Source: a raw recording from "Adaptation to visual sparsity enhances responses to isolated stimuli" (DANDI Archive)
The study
The authors use two-photon calcium imaging in the optic lobe of living, head-fixed Drosophila to ask whether and how neurons of the ON (brightening) and OFF (darkening) motion-vision pathways adapt to stimulus sparsity, that is, whether contrast changes are rare and isolated or dense.

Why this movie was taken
It is one of many recordings collected to compare cell types; here Tm3 neurons, ON-pathway medulla cells, express GCaMP6f (brighter = more calcium) in a female 2-7 days old. The fly views light and dark patterns, but the file does not record which stimuli were given, or when. Top panel: fluorescence in one optical plane. Bottom panel: difference from each pixel's median in this clip (grey none, white brighter, black dimmer). The clip is about one minute, starting 1.4 min into a 15 min recording; 195 frames, each the average of 4 raw frames (stated 13 frames/s, so about 0.31 s per frame; the file also carries a conflicting rate of 3). Background subtracted and smoothed; bleaching not corrected. Speckle is photon noise; paired black and white edges may be tissue motion, faint stripes stray stimulus light. Scale not recorded; orientation may be rotated or mirrored.

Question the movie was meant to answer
Does calcium in Tm3 neurons change while the fly is shown visual patterns, and if so where in the field, when, and in which direction?

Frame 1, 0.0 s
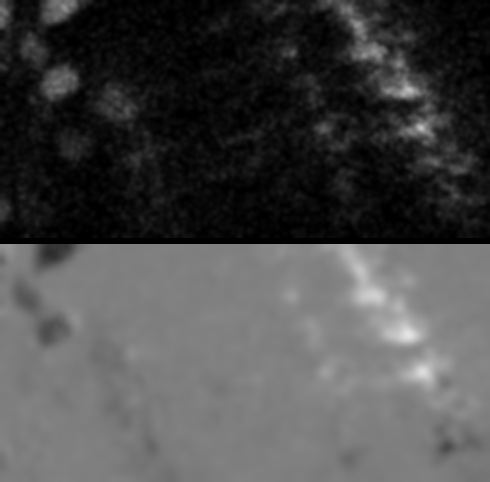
Tm3 neurons are columnar cells of the fly's medulla, repeated across the retinotopic map, so neighbouring arbors sample neighbouring points in visual space. In other work, their lamina input L1 signals darkening, and glutamate acting through GluClα, together with GABA acting through Rdl, shapes their response to brightening (PMC6845231). Brightening is thought to lift inhibition, so Tm3 depolarises, calcium enters, and its probably cholinergic synapses help drive the T4 motion detectors (PMC5435463). GCaMP6f reports that calcium, more slowly than the voltage changes behind it. The experiment probes whether such responses adapt to how rare or dense contrast changes are.

The round profiles on one side are probably Tm3 cell bodies in the cortex. The oblique, patchy band farthest from them is most likely the output layer, M9/10, its clumps roughly matching columns, and the fainter parallel row between is perhaps the M5 dendrites; those layers, with M1, are where others image Tm3 (PMC6845231). The assignment rests on depth alone.

At this moment calcium is unevenly distributed along the arbor band: several adjacent clumps stand well above their clip median and spots in the fainter row are modestly raised, whereas the band's far end is near or below median. This suggests that part of the retinotopic map is active, possibly by brightening there. Several somata sit below their median, but a pale rim beside one suggests tissue displacement contributes, so I would not read this as inhibition.

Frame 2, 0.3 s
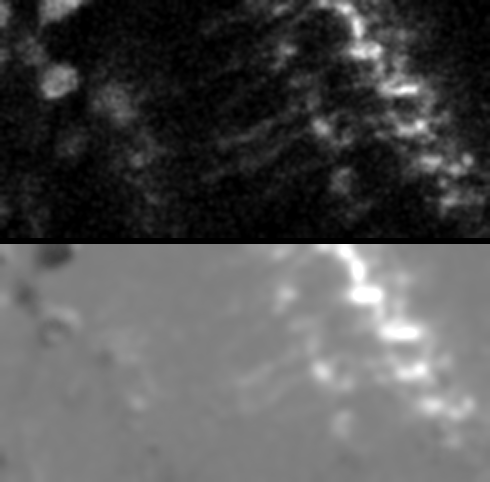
Calcium is rising along the whole visible arbor band, as expected if many neighbouring Tm3 cells depolarise together. The clumps that were already raised climb further above median within about 0.3 s. Most of the far end, at or below median a moment ago, now joins them with several distinct spots above it, although its last columns are still near median. The fainter parallel row rises too, and thin oblique strands on its somatic side, probably Tm3 neurites, now stand slightly above median. Arbors at two depths rising together fits a signal shared along each cell.

The earlier frame therefore probably caught the start of a broader response, rather than activity confined to part of the map. Widespread brightening could explain this, as could an edge sweeping across the columns; two frames cannot separate them. The finer texture suggests that a small focus shift also contributes.

The cell bodies respond less strongly. The best-defined soma rises from below to about its median, gaining roughly 40% while the leading arbors about double. In many fly neurons the soma hangs off a thin neurite, away from the synapses, so its calcium often follows arbor activity weakly or late.

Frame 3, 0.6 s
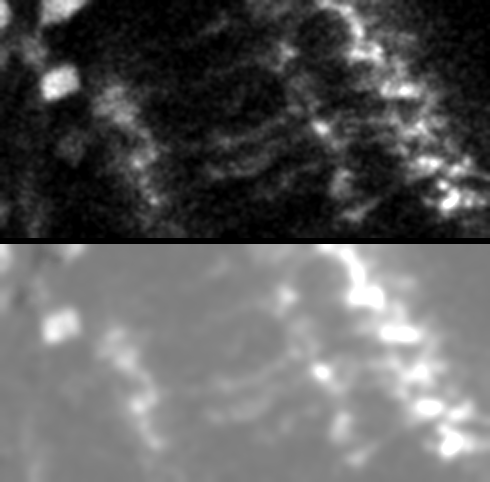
Calcium is now raised through much of the Tm3 population, and the somata have joined the arbors. The best-defined cell body, near median a moment ago, stands almost uniformly above it at about twice its previous signal, and parts of its neighbours rise too. Having started later and more weakly, it probably lags its arbor, as depolarisation spreads along the neurite and opens calcium channels there. Sideways tissue movement is too small to explain the jump, though axial movement may contribute.

A chain of patches nearest the cell bodies also brightens, probably a further, more superficial arbor layer, while connecting neurites stand out more clearly. Signals at several depths favour activity shared along each cell.

Along the main arbor band, the earliest active clumps climb only about another fifth to a quarter, whereas the far end climbs sharply and reaches half its peak roughly 0.6 s after them. This stagger makes an edge crossing neighbouring columns more plausible, but columns responding at different speeds to one brightening, or a focus shift, could look similar.

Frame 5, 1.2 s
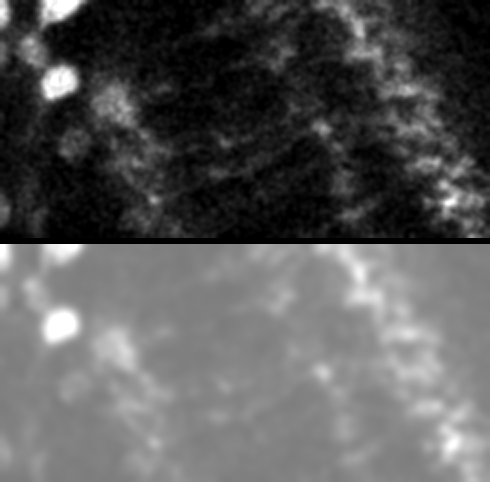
Calcium is now falling in the Tm3 arbors while the cell bodies hold near their peak. The main band is near its peak at 0.9 s, with some clumps already slipping, then loses a third or more of its excess by 1.2 s, though still above median. The fainter parallel row, the connecting neurites and the layer nearest the somata fade too. The conspicuous soma, by contrast, climbs strongly to 0.9 s and hardly changes by 1.2 s; its neighbours also peak at about 0.9 s and then ease only slightly, if at all. The brightest somata approach the display's ceiling, so their exact peak is uncertain.

Thin arbors have much membrane for their volume, so they probably load and clear calcium quickly, whereas somata lag and integrate. This supports the delayed somatic response suggested earlier.

Stray stimulus light, judged from photon noise in unlabelled tissue, rises with the arbors and peaks at about 0.9 s, so brightening on the screen probably drove this response. It has dimmed only slightly by 1.2 s, so the arbor decline could be Tm3's own transience, an edge leaving these columns, or both. The nearly shared decline along the band gives the sweeping-edge idea no added support.

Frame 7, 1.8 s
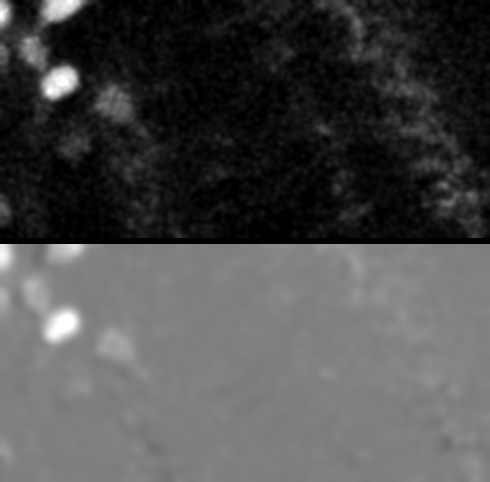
Tm3 arbors have nearly completed their calcium transient, while the cell bodies still hold theirs. The main band fades along its whole length by 1.5 s and lies close to its clip median by 1.8 s, with only slight excess near one end. The fainter row, the connecting neurites and most of the layer nearest the somata fade with it. GCaMP6f itself takes a few tenths of a second to decay, so calcium entry had probably largely ceased by about 1.2 s, leaving pumps and buffers to clear the arbors. Tiny dark spots at the far end may be slight displacement or the first columns to fall below the clip median; neither shows inhibition below rest.

The conspicuous soma remains far above median, and its neighbours decline only modestly. This supports slower somatic clearance, expected from a larger volume per membrane area, though axial movement could still inflate the somatic signal. One patch I grouped with the superficial layer persists as a rounded profile, so it probably includes a soma.

Stray screen light is also falling, to roughly half its peak by 1.8 s. Darkening that restores L1 inhibition therefore probably contributes to the decline, but the arbors fall faster than the light does, leaving room for self-limiting excitation or an edge leaving these columns.

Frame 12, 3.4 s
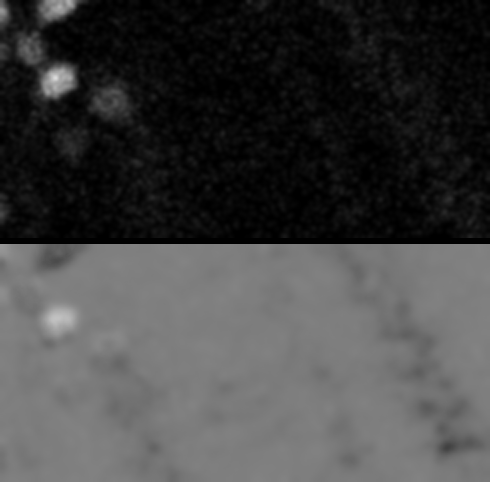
Tm3 arbors have fallen from near their clip median to below it, and calcium seems to be settling at a low level. The main band's far end drops first, by 2.2 s, and the rest follows by 2.8 s, then changes little. The fainter row and the layer nearest the somata also sink. Stray screen light has fallen most of the way to its lowest level too, so these columns probably now face a dark screen, where L1 inhibition should be restored and tonic calcium entry low. Below median need not mean below rest: if these cells are active for much of the clip, the median includes that activity, and this may simply be their level in the dark.

The cell bodies clear more slowly. The conspicuous soma fades steadily but is still above median at 3.4 s, while most neighbours approach theirs. One soma at the field's edge falls below, perhaps partly through a slight tissue shift.

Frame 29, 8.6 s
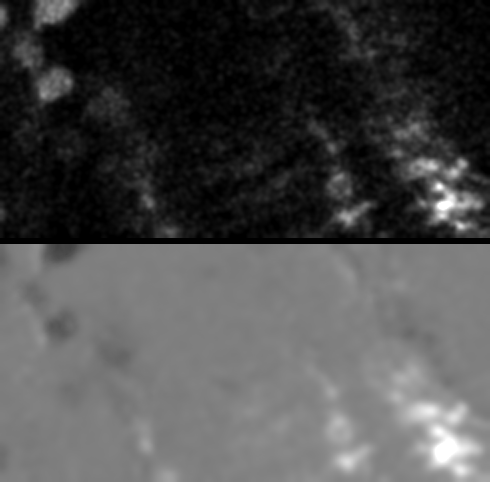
Tm3 arbors end a quiet spell of several seconds with a new calcium rise, concentrated in one part of the retinotopic map. The arbors stay flat and low through 6.8 s, while stray screen light is at its lowest from about 4 to 6 s. The light then climbs gradually, and calcium creeps up first at the near end of the main band at 7.1 s and along much of the band by 7.7 s. From 8.3 s it surges at the end that had lain deepest below median, strongly by 8.6 s, while the opposite end stays near or slightly below it. The fainter row and the layer nearest the somata rise toward the same side of the field, and faint neurites reappear between layers, as expected if the same columns are excited through their depth. Growing light on the screen, for example an arriving bright edge, could release these Tm3 cells from L1 inhibition; the pattern itself is unknown.

The conspicuous soma drains below median by about 4.9 s, supporting slow somatic clearance, and is lowest at about 7.1 s. By 8.6 s it and its neighbours have begun to climb, though still below median: they lag, or belong to less active columns. Tissue displacement cannot explain so large an arbor increase.

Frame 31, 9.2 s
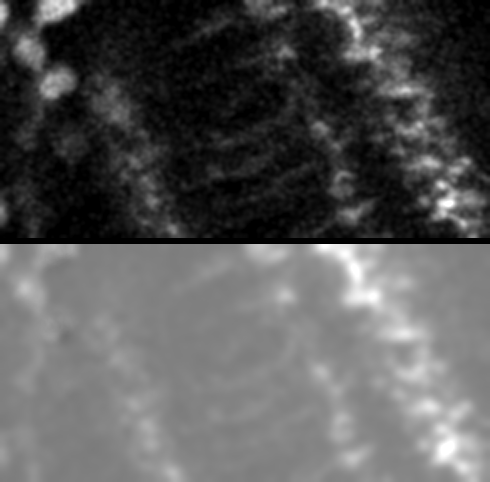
Tm3 excitation spreads from one part of the retinotopic map to the whole visible arbor band, in two steps. At 8.9 s calcium still peaks in the columns that surged first, while the opposite end stays at or slightly below median. By 9.2 s that opposite end rises steeply and the middle follows more moderately, as the first clumps begin to decline. The fainter row and the layer nearest the somata fill in along their lengths, and neurites between them stand out, supporting excitation of whole cells.

A slow edge should recruit columns one after another, but the active boundary barely moved from 8.6 to 8.9 s. A second brightening elsewhere, or a fast, wide stimulus, therefore fits better.

One soma jumps above median at 8.9 s and others return to or slightly above theirs. It may belong to the early columns, though tissue movement could contribute to so abrupt a somatic change.

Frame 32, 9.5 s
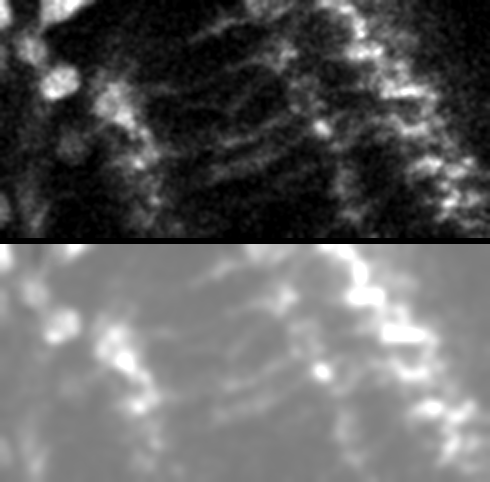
Tm3 excitation now peaks in the columns recruited later, while the end that surged first lets its calcium fall. In the main band, that first end fades though still above median, while the middle climbs strongly and the opposite end stays high or rises slightly. The fainter row shifts the same way, with one focal spot brightening sharply. The layer nearest the somata changes most: patches midway along it leap from barely above median, while its first-active end dims. Neurites crossing between layers stand out, and because they run obliquely, those patches may belong to the late-recruited columns.

This staggered rise and fall makes a stimulus passing across the columns more plausible than I judged at 9.2 s, though separate local brightenings still fit.

A soma near median a moment ago now stands almost uniformly above it, and others rise too, consistent with lagging somatic calcium. However, tissue has shifted slightly and details sharpened, so a focus change probably exaggerates the jumps in somata and superficial layer.

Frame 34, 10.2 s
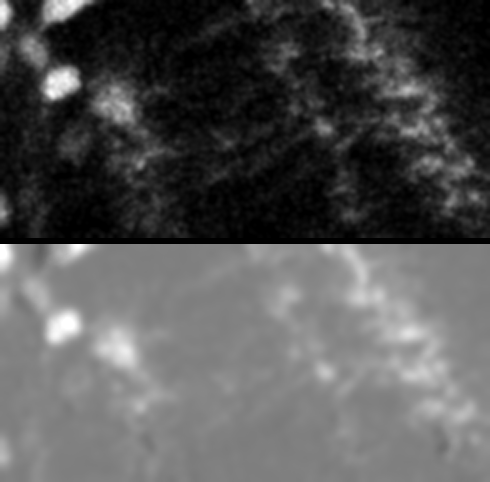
Tm3 arbors are now clearing their second calcium transient, and the best-defined soma has just passed its peak behind them. The main band falls at every point by 9.8 s and further by 10.2 s. The end that surged first is nearest its median, while the later-recruited middle and opposite end stay moderately raised. That order suits a staggered drive that ended nearly everywhere, but cannot separate a passing edge from local brightenings. The fainter row and connecting neurites fade together, as expected if excitation ends throughout each cell. A fall this fast suggests that calcium entry dropped soon after 9.5 s. Stray screen light peaks with the arbors at 9.5 s and has fallen by about half by 10.2 s, so darkening that restores L1 inhibition probably contributes, although Tm3 excitation may also be ending by itself.

The soma still climbs to 9.8 s as the arbors fall, then eases only slightly by 10.2 s, repeating the lag and slow clearance of the first response; its rise at 9.5 s was probably more genuine than I allowed. The rounded profile in the superficial layer likewise peaks at 9.8 s and outlasts the patches beside it, strengthening the case that it includes a soma. Slight tissue shifts may still affect somatic amplitudes.

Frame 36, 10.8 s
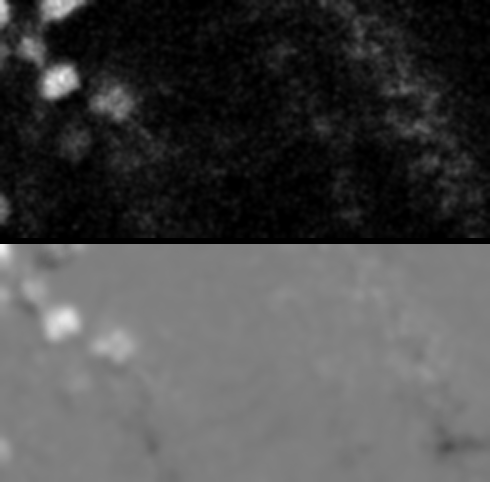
Tm3 arbors complete their second calcium transient, while the cell bodies, past their peak, still hold much of theirs. The main band loses most of its excess by 10.5 s and sits close to its median by 10.8 s. A drop that steep is about as fast as GCaMP6f itself usually decays, so calcium entry had probably largely stopped by about 10.2 s. The end that surged first reaches baseline first, with a small patch already below median at 10.5 s, while faint excess lingers in the middle and toward the opposite end. The stagger thus persists into recovery, though this still cannot tell a passing edge from separate local brightenings. The fainter row and connecting neurites fade almost completely alongside.

The conspicuous soma keeps declining, but only modestly, repeating the slow somatic clearance after the first response. The rounded profile in the superficial layer dims faster yet stands alone as its neighbouring patches vanish, further supporting a soma there. Small tissue shifts contribute dark rims beside some somata.

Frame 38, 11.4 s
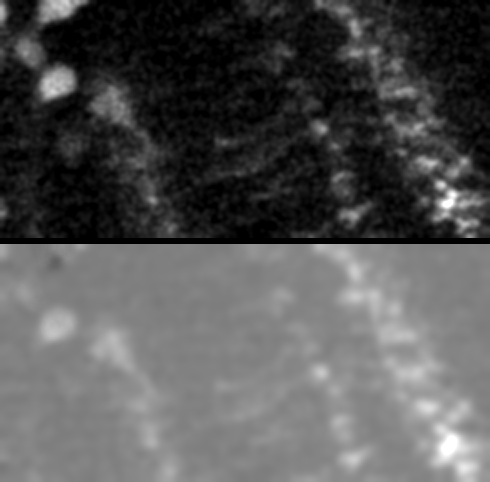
Tm3 arbors fire off a third calcium transient almost as soon as the second has cleared. At 11.1 s the main band sinks below median along its length, most deeply at the far end, which is back near its dark-screen level. By 11.4 s it rises everywhere, along with the fainter row, the layer nearest the somata and the neurites between them. Excitation throughout each cell again fits best, and only about 2 s after the last peak the arbors can still respond strongly.

The end that surged first last time now rises most, from deepest below median to far above it. Those columns may be driven harder, or their arbors may simply lie best in the focal plane. Recruitment is nearly simultaneous, all columns reaching half their peak within about 0.1 s of each other, unlike the second response's visible stagger. Stray screen light also jumps in this one step instead of ramping up as before, so a sudden, broad brightening fits better than a moving edge.

The conspicuous soma keeps dimming as the arbors rise, so it is still clearing the previous response and has not yet registered this one. Slight tissue displacement cannot explain the arbor surge.

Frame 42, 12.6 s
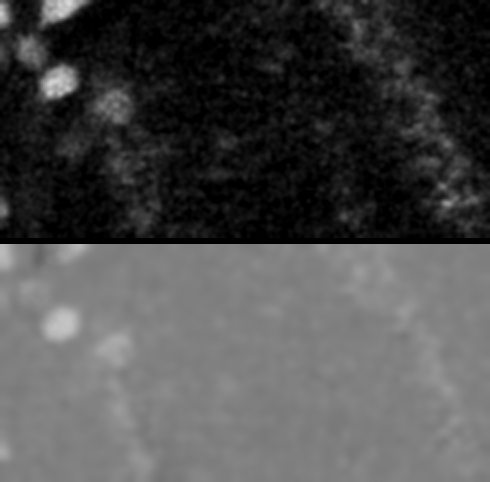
Tm3 arbors bring their third calcium transient to a peak and clear most of it within about a second. At 11.7 s the whole main band climbs again, including the columns opposite those that rose most at first, and the fainter row, superficial layer and connecting neurites strengthen with it. All then fall from 12.0 s, leaving only a trace above median along the main band by 12.6 s. Unlike the second response, the columns share nearly one peak and one decline, which favours a broad excitation such as widespread brightening.

Stray screen light does not go dark again: it stays high through 12.3 s and eases only a little by 12.6 s. The arbors therefore lose most of their calcium under a screen that is still bright overall, which favours transient Tm3 excitation over restored darkness, although light could have left these particular columns. Tm3's ON relatives also show a peak and then a lower plateau during steady light (Mi1, PMC6845231).

The conspicuous soma reverses its decline at 11.7 s, peaks with the arbors and drains more slowly, still well above median at 12.6 s. Its rise lags less visibly than before, but its clearance is again slow. The rounded superficial profile also outlasts most of its layer, as a soma would, although slight tissue displacement by 12.6 s makes its amplitude and that layer's less certain.

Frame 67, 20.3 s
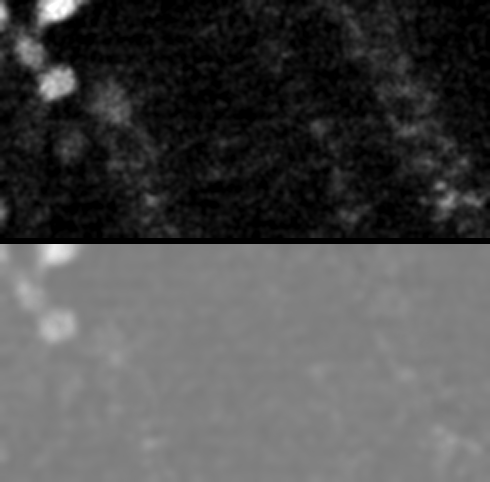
Tm3 arbors re-enter a raised-calcium state and keep it, with repeated small surges, while the screen's overall light stays steady. Calcium dips near or below median at 13.2 s, recovers along the whole main band within about 0.3 s, and stays clearly raised to 17.2 s, increasingly toward the end farthest from the visible cell bodies, with a local peak at 16.9 s. It dips at 17.5–18.5 s, surges again at 18.8 s and across all columns at 19.7 s, and is only slightly raised at 20.3 s. These surges are about a quarter to a third as large as the earlier transients.

The fainter row, superficial layer and connecting neurites rise and fall with the main band, so whole cells are probably excited. With stray light constant on average, a pattern that brightens some points while darkening others, at a higher rate than before, would fit; slight focus changes could add to the flicker.

The conspicuous soma climbs from 13.5 s to about 17.8 s, and two neighbours keep gaining until about 19.4 s, while the arbors do not grow. That is what slow somatic clearance should produce when closely spaced responses add up.

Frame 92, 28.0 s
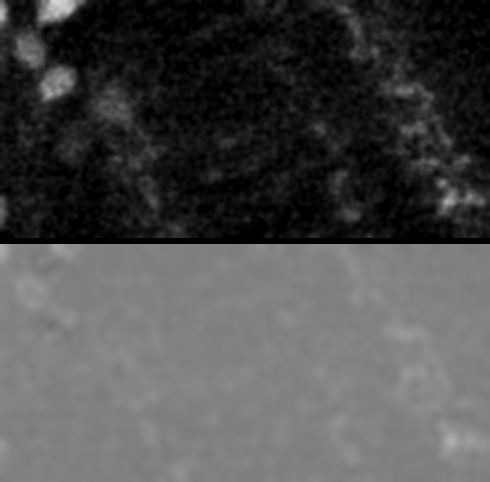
Tm3 arbors step down from their raised state and settle into smaller, brief rises. Calcium is raised again at 20.9–21.2 s, mostly toward the far end, dips at 21.5 s, and lifts along the whole main band at 22.8 s with the superficial layer. By 23.4–24.0 s the band lies below its median but still two to three times above its dark-screen level of 3–7 s, so these cells are less active, not silent. Small, band-wide rises follow at 24.9 and 25.8 s. Calcium returns mostly at the far end by 26.8–27.1 s, then modestly along the band by 28.0 s. Stray screen light stays constant on average, so returning darkness does not explain the step down; a change of pattern or adaptation could. Displaced edges and sharper texture mean tissue movement also contributes around 23.4 and 28.0 s.

The conspicuous soma and its neighbours lose much of their excess between 21.5 and 24.0 s, the edge soma fastest, just after the arbors drop at 23.1 s. This fits somata integrating arbor responses: they drain once the arbors stop refilling them. Their paired edges indicate some displacement as well.

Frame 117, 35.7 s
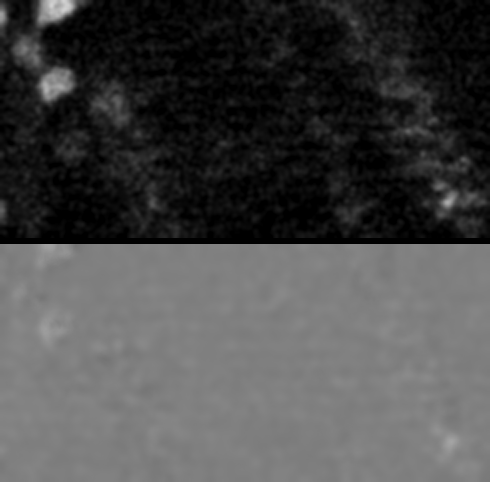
Tm3 arbors give one more small response along the whole band, and the activity that follows stays mostly in the columns farthest from the visible cell bodies. At 28.6 s the main band, the superficial layer and connecting neurites all rise together; at 29.2 s the near end is still modestly raised, and by 30.5 s nearly the whole band is close to median. The far-end clumps then rise intermittently: at 32.0 s, 33.2–33.5 s and most strongly at 34.2 s, falling back to median between these and again by 35.1–35.7 s, when only one spot stays bright. Other columns and layers join weakly, most visibly at 34.2 s.

Repeated local brightening would fit, but focus could favour this cluster. Faint stripes of stray stimulus light are present here as they have been since about 11.4 s, so the screen seems to stay lit, and this local activity occurs without a change in overall brightness.

The conspicuous soma hovers around its median until 34.2 s and ends partly above it, but its changing edges indicate displacement, so I would not count this as a clear calcium response.

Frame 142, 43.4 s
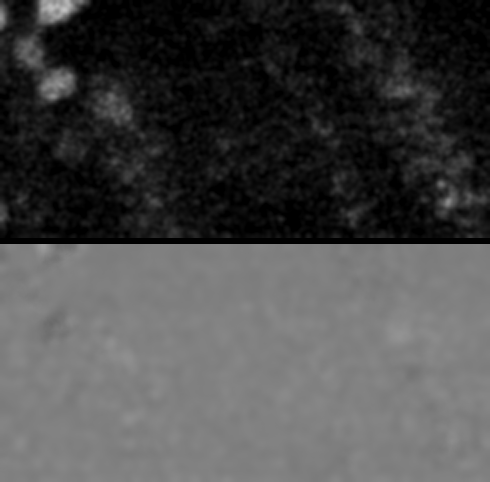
Tm3 arbors become less active still, with only brief, weak rises. At 36.6 s the whole main band, the fainter row and the superficial layer lift slightly together; a smaller lift follows at 38.5 s, and the near end rises alone at 41.8 s. The far-end cluster loses its local excess by 36.9 s, then mostly stays near or below its median, with a dark spot at 40.9 s, so the drive favouring those columns has probably weakened. The faint rise in mid-band clumps and the superficial layer at 43.4 s is too small to call a response. Even so, the main band averages about three to four times its dark-screen level of 3–7 s, so it is not silent.

The conspicuous soma holds a small excess until about 37.2 s, drains below median by about 38 s and stays low. This orderly fall suggests that the excess included some real calcium, which I may have dismissed too readily, although displacement could contribute. A large arbor transient in this cell would probably have left slowly clearing somatic calcium. Stray screen light is steady, so darkness does not explain the low activity; weak or sparse local contrast, or adaptation, could.

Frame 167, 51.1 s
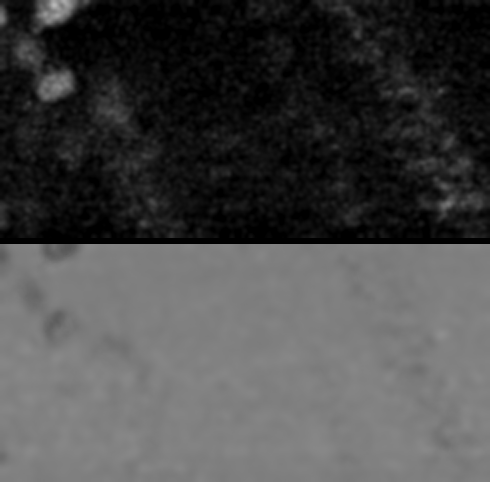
Tm3 arbors lose calcium at all depths for about two seconds, then regain it abruptly without a strong response. Between 43.4 and 44.6 s the main band, the fainter row and the superficial layer all fall below median, most deeply at the end farthest from the visible cell bodies, to less than twice their dark-screen level. The activity at 43.4 s therefore still included tonic or recent calcium. Stray screen light stays nearly steady, so the screen did not go dark; a pause in local contrast or in effective drive would fit. Some arbor spots change position, so a focus shift may deepen the loss.

At 46.2 s the arbors return to or just above median within about 0.3 s, with the superficial layer and neurites joining. Smaller far-end rises follow at 47.7, 48.6 and 50.2 s before the band eases slightly below median by 51.1 s.

The conspicuous soma and its neighbours drain more slowly, reaching low levels only at about 45.5–45.8 s, a second after the arbors bottom out, and stay low when the arbors recover. That separation argues against focus alone and fits slow somatic calcium handling; they lighten only slightly by 51.1 s.

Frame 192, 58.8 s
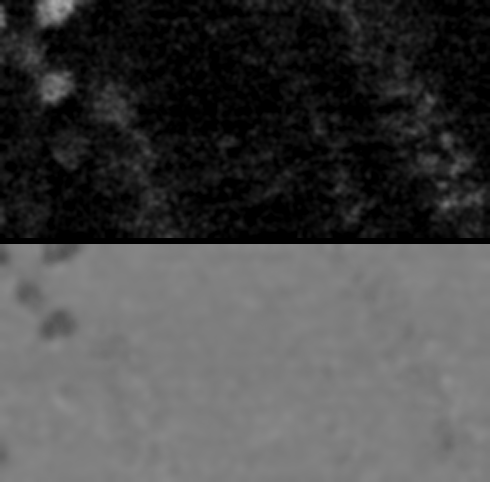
Tm3 arbors give a weak calcium response, sink, rise weakly once more and sink again. From 51.7 to 52.6 s clumps of the main band stand above median, at first along much of its length and finally at the end farthest from the visible cell bodies, with at most a faint rise in the superficial layer. They are near median again by 53.5 s and below it from 54.8 s to 56.3 s. At 56.6–57.2 s the band returns to or just above median, then falls below it until 58.5 s; the return toward median at 58.8 s is patchy and too small to call a response. Brief local brightening is plausible, but texture also sharpens, so focus may contribute. Even the low points stay about twofold or more above the dark-screen level of 3–7 s.

The conspicuous soma comes nearest its median at 51.7–52.6 s, with the arbors, then drains to its lowest level by about 56.0 s, its neighbours following. That level matches the one it reached in the dark at about 7 s, so bleaching is probably minor, and somatic calcium left by the frequent earlier responses has simply drained. Weak local stimulation and adaptation remain indistinguishable.

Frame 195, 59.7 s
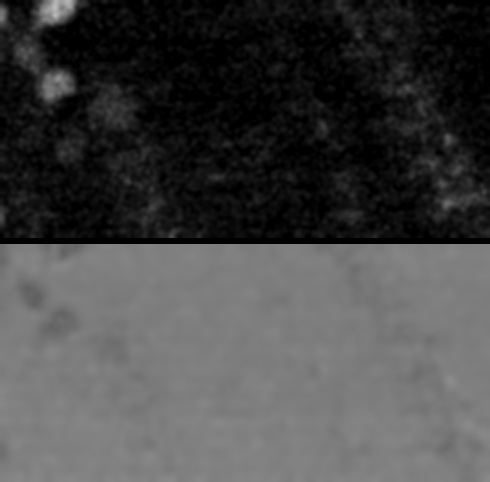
Tm3 arbors make at most a small, brief calcium rise before dipping again. At 59.1 s the main band and the superficial layer lift slightly, and at 59.4 s the excess is clearest in clumps farthest from the visible cell bodies. By 59.7 s nearly all the arbors are at or just below median, still above their dark-screen level of 3–7 s. The patchy recovery at 58.8 s could have been its start, and weak local brightening might explain it. However, the space between layers also lightens at 59.1 s, so stray light or a focus change may contribute, and I would not count this as a firm response.

The conspicuous soma and the edge soma move partway back toward median from 58.8 to 59.7 s, continuing as the arbors fall. That order resembles the earlier somatic lag, but slight tissue movement is equally plausible. Nothing here approaches the population-wide transients of the first 13 s, although stray light suggests that the screen is about as bright overall as when the third one ended; whether local contrast weakened or Tm3 adapted remains open without the stimulus record.

